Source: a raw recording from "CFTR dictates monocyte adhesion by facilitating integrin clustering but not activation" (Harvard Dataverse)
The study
The authors ask how the chloride channel CFTR, mutated in cystic fibrosis, affects monocyte adhesion through integrins. Flow-chamber recordings were made on three days, with or without the chemokine CCL2 and with 0, 10 or 50 uM CFTR inhibitor.

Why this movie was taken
It is one of many short fields collected to compare monocyte behaviour under flow between treatments. Here cells had CCL2 and 50 uM CFTR inhibitor (compound and timing not recorded); no addition during the movie is recorded. The paper describes a chamber coated with P-selectin and ICAM-1. Monocyte source is not recorded for this assay. Greyscale is transmitted light with DIC-like relief; nothing is fluorescent and integrins cannot be seen. Dark bands at top and bottom appear to be channel walls. Flow runs right to left (inferred from motion). Single panel, 512 x 512 px, about 0.97 um per pixel (inferred); 30 raw frames, 0.1 s apart (rate inferred), 0 to 2.9 s, without registration. Shear stress and time since flow began are unknown; cell density differs between fields. 'Adherence' names the assay, not each cell's behaviour.

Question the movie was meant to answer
With CCL2 and CFTR inhibitor, which cells move or stay in place under flow, and how do they move?

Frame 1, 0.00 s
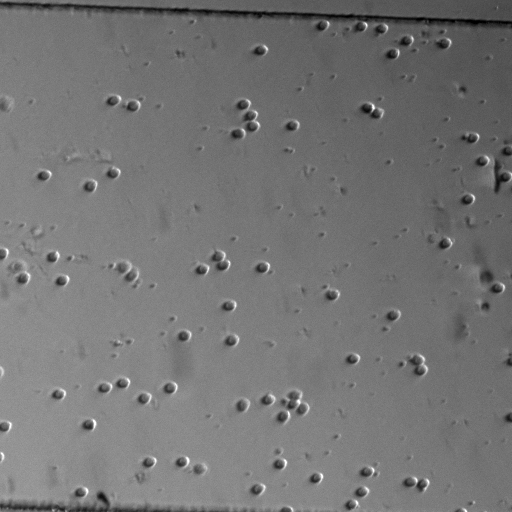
These monocytes have settled in a flow channel whose coating stands in for inflamed vessel wall. In other work, P-selectin on such surfaces binds PSGL-1 on monocyte microvilli through bonds that form and break within fractions of a second, so cells tether and roll. CCL2, acting through CCR2, then switches integrins such as LFA-1, Mac-1 and VLA-4 toward high affinity; the first two bind ICAM-1 and can halt the cell. CFTR may influence that switch, through chloride or through signalling, and the inhibitor tests this: poor integrin activation should leave more cells rolling or detaching, while intact activation should leave them held.

At this moment dozens of monocytes, roughly 13 µm across, lie between the channel walls, mostly sharp and in one focal plane, as expected for cells at or very near the coated surface. They are rounded, with no obvious spreading or polarised front, so none has visibly begun to crawl. Several sit in pairs or groups of three or four, perhaps because captured cells catch others from the flow, or because they arrived clumped. A few paler, blurred cells probably lie above the surface or are moving. One frame cannot separate arrested from rolling cells; displacement over the coming tenths of seconds will.

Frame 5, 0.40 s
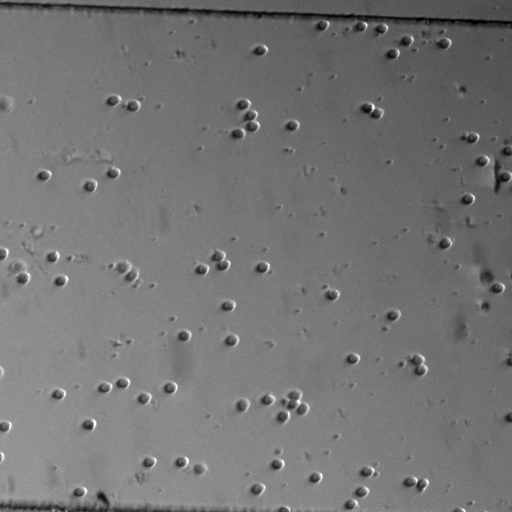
Most of these monocytes are held against the flow: nearly all keep their positions to within about 0.1 µm for 0.4 s, including those in groups. A few creep downstream while staying round and in focus. The clearest, a single cell toward the lower channel wall, advances a little over 2 µm, and another at that wall almost 3 µm, roughly 6 to 7 µm/s; several others shift by 0.5 to 1.4 µm. That is a fraction of a cell diameter, so these cells are probably being slowed by adhesion, with P-selectin–PSGL-1 bonds breaking at the rear as new ones form in front. Rotation is not resolved, so rolling is inferred.

The held cells could be integrin-arrested on ICAM-1, or rollers paused on selectin bonds; 0.4 s is too short to tell. Some integrin activation may therefore persist despite the inhibitor, but this is not yet shown. The paler cells I thought might be moving also stay put, so motion does not explain their blur.

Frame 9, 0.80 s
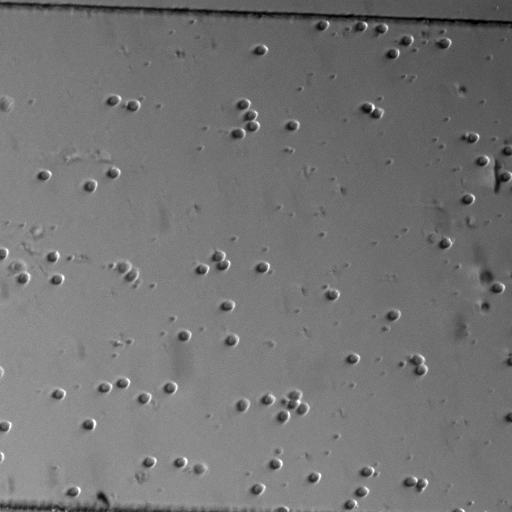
Most of these monocytes have now resisted the flow for 0.8 s, including the clusters, which keep their arrangement. A small minority moves in steps, as expected if a few short-lived bonds hold each cell. One single cell toward the upstream-facing side of a group near the downstream end slips a little over 2 µm within 0.1 s, then slows, gaining only about 1.4 µm in the next 0.3 s. A cell beside the lower wall, also near the downstream end, creeps at first, then slips about 3 µm between 0.6 and 0.7 s and slows again, covering about 6 µm in total. Several others shift only 1 to 2 µm.

A jump followed by slowing probably means that a load-bearing P-selectin–PSGL-1 bond, or a stretched tether, gave way and new bonds caught the cell; differences between cells could reflect fewer bonds, though patchy coating is also possible. The first cell had barely moved before it slipped, so a brief standstill need not mean integrin arrest. The longer hold of most cells fits ICAM-1 binding despite the inhibitor, but prolonged selectin pauses or nonspecific sticking remain possible.

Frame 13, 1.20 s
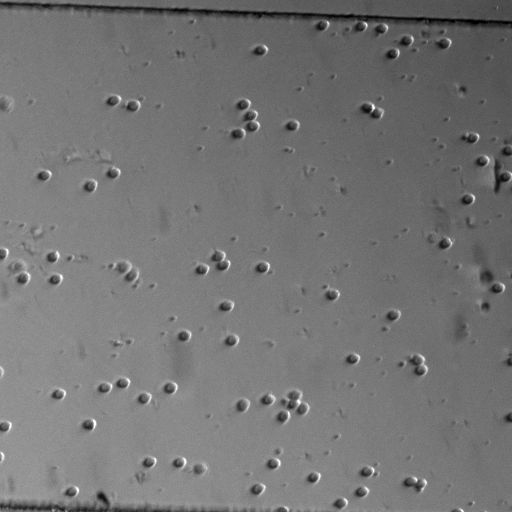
A few monocytes keep slipping while the rest remain held, and their motion looks like a cycle of bond loss and recapture. A different cell beside the lower wall, farther upstream than the one that slipped before, has crept only about 1 µm so far and is nearly still at first. It then travels about 8 µm between 0.9 and 1.1 s, at least 40 µm/s, smeared midway, before almost stopping again. A last load-bearing P-selectin–PSGL-1 bond probably broke, letting flow carry the cell until new bonds caught it. The renewed stop makes steady loss of adhesion less likely.

The two cells that slipped earlier, both toward the downstream end, now only creep, gaining 1 to 2 µm, and a few others advance by similar amounts. One member of a lower pair edges toward its stationary neighbour, so touching cells need not share one anchorage.

Most cells have now held for 1.2 s, still rounded. This strengthens the case for firm adhesion in the presence of the inhibitor, but without an untreated field it cannot show whether the inhibitor changed the held fraction.

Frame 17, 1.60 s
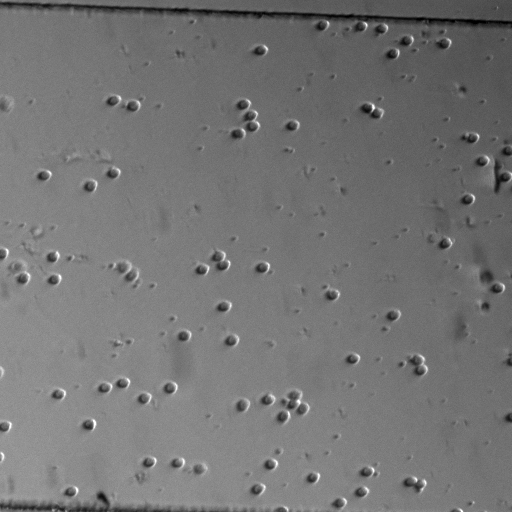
The few mobile monocytes now move by slow creep instead of jumps, so adhesion bonds are probably slowing them throughout. A single cell in mid-channel drifts about 2 µm downstream, mostly in the first 0.3 s. Another toward the lower wall covers 2 to 3 µm, giving both averages near 5 to 7 µm/s. Other mobile cells near the lower wall and downstream end shift by less than 2 µm. Active crawling cannot explain this: in other work patrolling monocytes crawl at mean speeds below about 0.6 µm/s, and they can stay round while doing so, so speed rather than shape excludes it (PMC8485030). Slow rolling through P-selectin–PSGL-1 turnover is likely, but a membrane tether lengthening under load could also let the cell body drift while its anchor holds.

Most monocytes, grouped or single, have now kept their places for 1.6 s, and I see no held cell leave. Most movers so far lie in the strip along the lower wall, with held cells among them. The clustering points to something local, such as sparse coating; the mixture means that bond number or integrin activation probably differs between cells as well.

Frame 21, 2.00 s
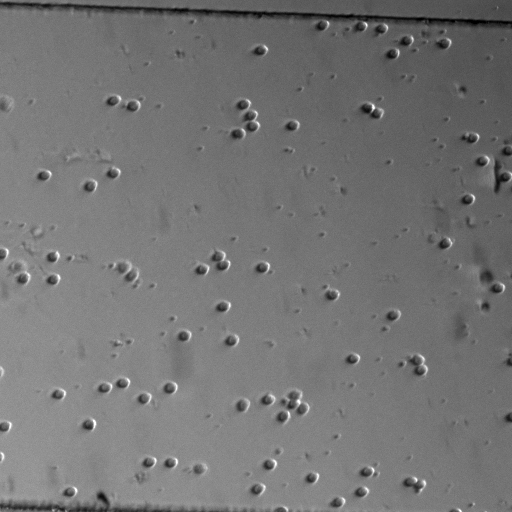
Jumping has returned: one round monocyte toward the lower wall slips about 5 µm downstream within the first 0.1 s, about 50 µm/s on average, gains about another micrometre, then almost stops. It probably lost its last load-bearing P-selectin–PSGL-1 bond and was caught again before travelling much more than half its diameter. A tether stretching suddenly would look similar. The stop comes well short of the held cell downstream, so the channel surface, not that neighbour, probably caught it. This cell had been creeping before it slipped, so creep and slip can be phases of one stop-and-go motion.

The mid-channel creeper has slowed to about 1 µm over 0.4 s, and the other mobile cells shift by about 1 µm. The rest, including the clusters, have now held for 2 s. Such persistence makes integrin–ICAM-1 arrest more likely than chance selectin pauses, though nonspecific sticking still fits and the inhibitor's effect remains unmeasured.

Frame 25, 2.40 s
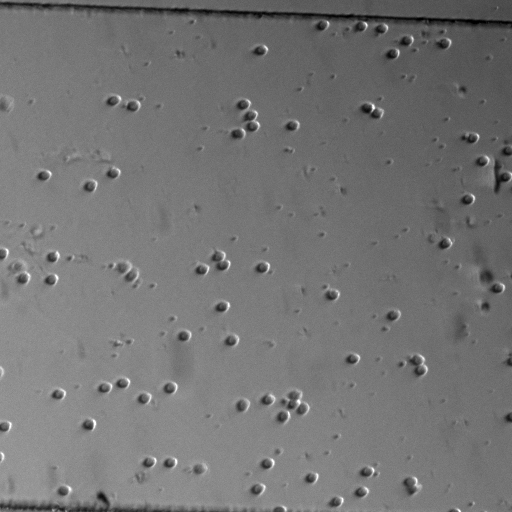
A monocyte in the pair near the lower wall has lost part of its hold and swung part-way around its stationary partner. It slides about 2 µm in 0.3 s, then between 2.3 and 2.4 s moves about 5 µm downstream and toward the wall, about 7 µm in all, ending blurred on the wall-facing side of a neighbour that stays put. Its own surface bonds probably failed, and flow pushed it against the held cell, which deflected it. A cell–cell bond, such as PSGL-1 to L-selectin, could also have made it pivot, but simple collision would look similar.

The cell beside the lower wall near the downstream end, which slipped in the first second and then crept, speeds up again: it gains under 0.5 µm in the first 0.1 s, then about 1, 2 and 3 µm in successive 0.1 s steps, consistent with bonds failing faster than new ones form. Another nearby drifts 2 to 3 µm, and a few others 1 to 2 µm.

Most cells have now held for 2.4 s, so movement still comes from a small, weakly attached minority.

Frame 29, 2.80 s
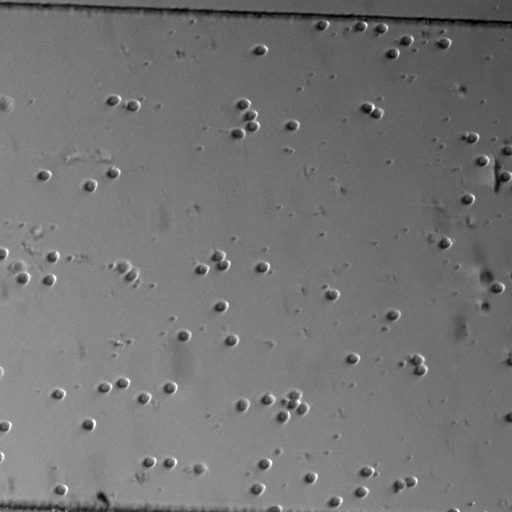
The loosened monocyte of the pair near the lower wall has travelled around its stationary partner to its downstream side. It covers about 14 to 15 µm in 0.4 s, turns back from the wall, and ends sharp and about one cell diameter from its partner, apparently still touching. A freed cell could also curve around an obstacle at low Reynolds number, but it should then be carried off. Slowing in the partner's lee instead suggests that a cell–cell bond, perhaps PSGL-1 to L-selectin, acts as a pivot, or that new P-selectin bonds caught it there. The partner bears this disturbance almost without moving, so it is firmly anchored.

Other weakly held cells advance 1 to 4 µm, mostly near the lower wall. Most creep, consistent with selectin-bond turnover, but one against the wall covers nearly all of its 4 µm in the last 0.2 s, another slip.

Most monocytes have now held for 2.8 s, still round. Integrin–ICAM-1 arrest with the inhibitor present remains likely but not directly shown, and its effect needs untreated fields.

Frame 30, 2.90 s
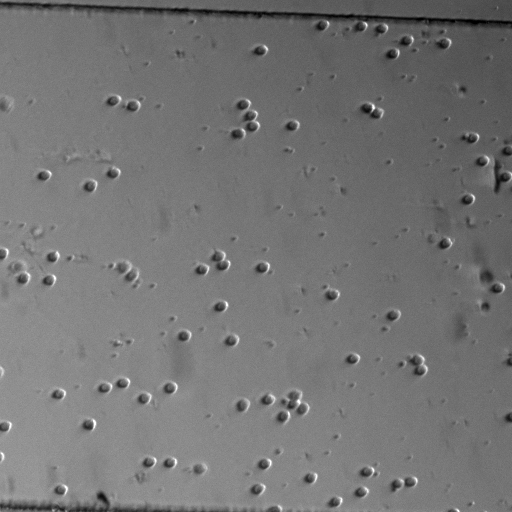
The loosened monocyte in the pair near the lower wall is still yielding to flow, but more slowly. It moves about 2 µm further downstream in 0.1 s, roughly 20 µm/s against about 36 µm/s during its swing, and now lies almost directly downstream of its unmoved partner, centres about 13 µm apart. That alignment fits a cell held by a cell–cell bond or stretching tether. New P-selectin bonds beneath it would also slow it, and with contact now marginal, the movie ends too soon to show whether it holds or detaches.

Elsewhere, shifts are at or below about 1 µm, so the other weakly held cells are creeping or pausing.

Over 2.9 s, most monocytes stayed round and in place while a minority moved in stop-and-go slips, probably on selectin bonds. Firm adhesion can thus persist with CCL2 and inhibitor present, probably through integrins; whether the inhibitor reduced it requires untreated fields.

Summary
Monocytes under flow are held by two kinds of bond. In other work, short-lived P-selectin–PSGL-1 bonds let cells tether and roll, while chemokine-activated integrins stop them on ICAM-1. Here, with CCL2 and CFTR inhibitor, about 65 of roughly 75 monocytes stayed within 0.5 µm of their starting place from 0 to 2.9 s, most within 0.1 µm. They stayed round and showed no displacement that would suggest crawling.

About ten cells moved downstream by roughly 5 to 25 µm, averaging about 2 to 9 µm/s. They crept, slipped and paused. One cell beside the lower wall jumped at 0.9–1.1 s, and another slipped at the start of the 1.6–2.0 s interval, later pausing from 2.4 to 2.9 s. Probably their few selectin bonds or tethers failed and new bonds caught them. From 2.3 s one member of a pair swung around its fixed partner, reaching its downstream side by 2.8 s. I saw no held cell carried away and no new arrival.

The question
The movie answers this partly. Comparing 0.00 with 2.90 s shows clearly which cells move: most single cells and nearly all groups stay, while about ten, mostly near the lower wall, advance. How they move is also fairly clear: frames around 0.9–1.1, 1.6–1.7 and 2.3–2.9 s show slips between slower phases. Rolling itself is inferred, because rotation is not clearly resolved.

The movie does not show which bonds hold the cells, but same-day fields without CCL2 help. There, 22 of 28 clearly tracked cells moved with inhibitor, and about 63 of 102 in two fields without it, usually by 5 to 10 µm in 2.9 s. With CCL2 and inhibitor, 8 of 57 moved here by the same strict count, and about 20 of 63 and 13 of 135 in two sister fields. Holding therefore goes with CCL2 even when inhibitor is present, which favours integrin arrest over long selectin pauses or nonspecific sticking. This rests on a few fields and unknown shear. No field with CCL2 but without inhibitor was compared, so whether CFTR inhibition reduced adhesion remains open.

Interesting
1. Weak adhesion is regional here. About eight of 14 cells near the lower wall move, against about two of 60 elsewhere, and cells near the opposite wall hold. In the two sister fields movers are scattered, so this is not a general rule for the treatment. Flow is usually slower beside a side wall, so sparse coating is a likelier cause than stronger drag, but this is a guess. Image fluorescent P-selectin and ICAM-1, map flow with beads, and compare fields.

2. A neighbour may recapture a loosened monocyte. The swinging cell slows in its partner's lee at 2.8–2.9 s, suggesting a PSGL-1–L-selectin bond, which neutrophils use to tether to one another in flow chambers (PMC5437312), though new surface bonds could do this. Confidence is low, from one event. Block L-selectin or PSGL-1 on one labelled population mixed with untreated cells, and film longer.

3. Small bodies on monocytes may reveal how they move. The cell that jumps at 0.9–1.1 s has a small projection on its upstream side until 0.9 s; afterwards this is gone and a bulge shows on its downstream side. Rolling over would do this, but a snapped tether with a change of shape would too. The swinging cell also carries a small body before and after its move. Platelets, fragments or debris are all possible. Confidence is low. Film faster at higher magnification, and stain CD41 and CD14.

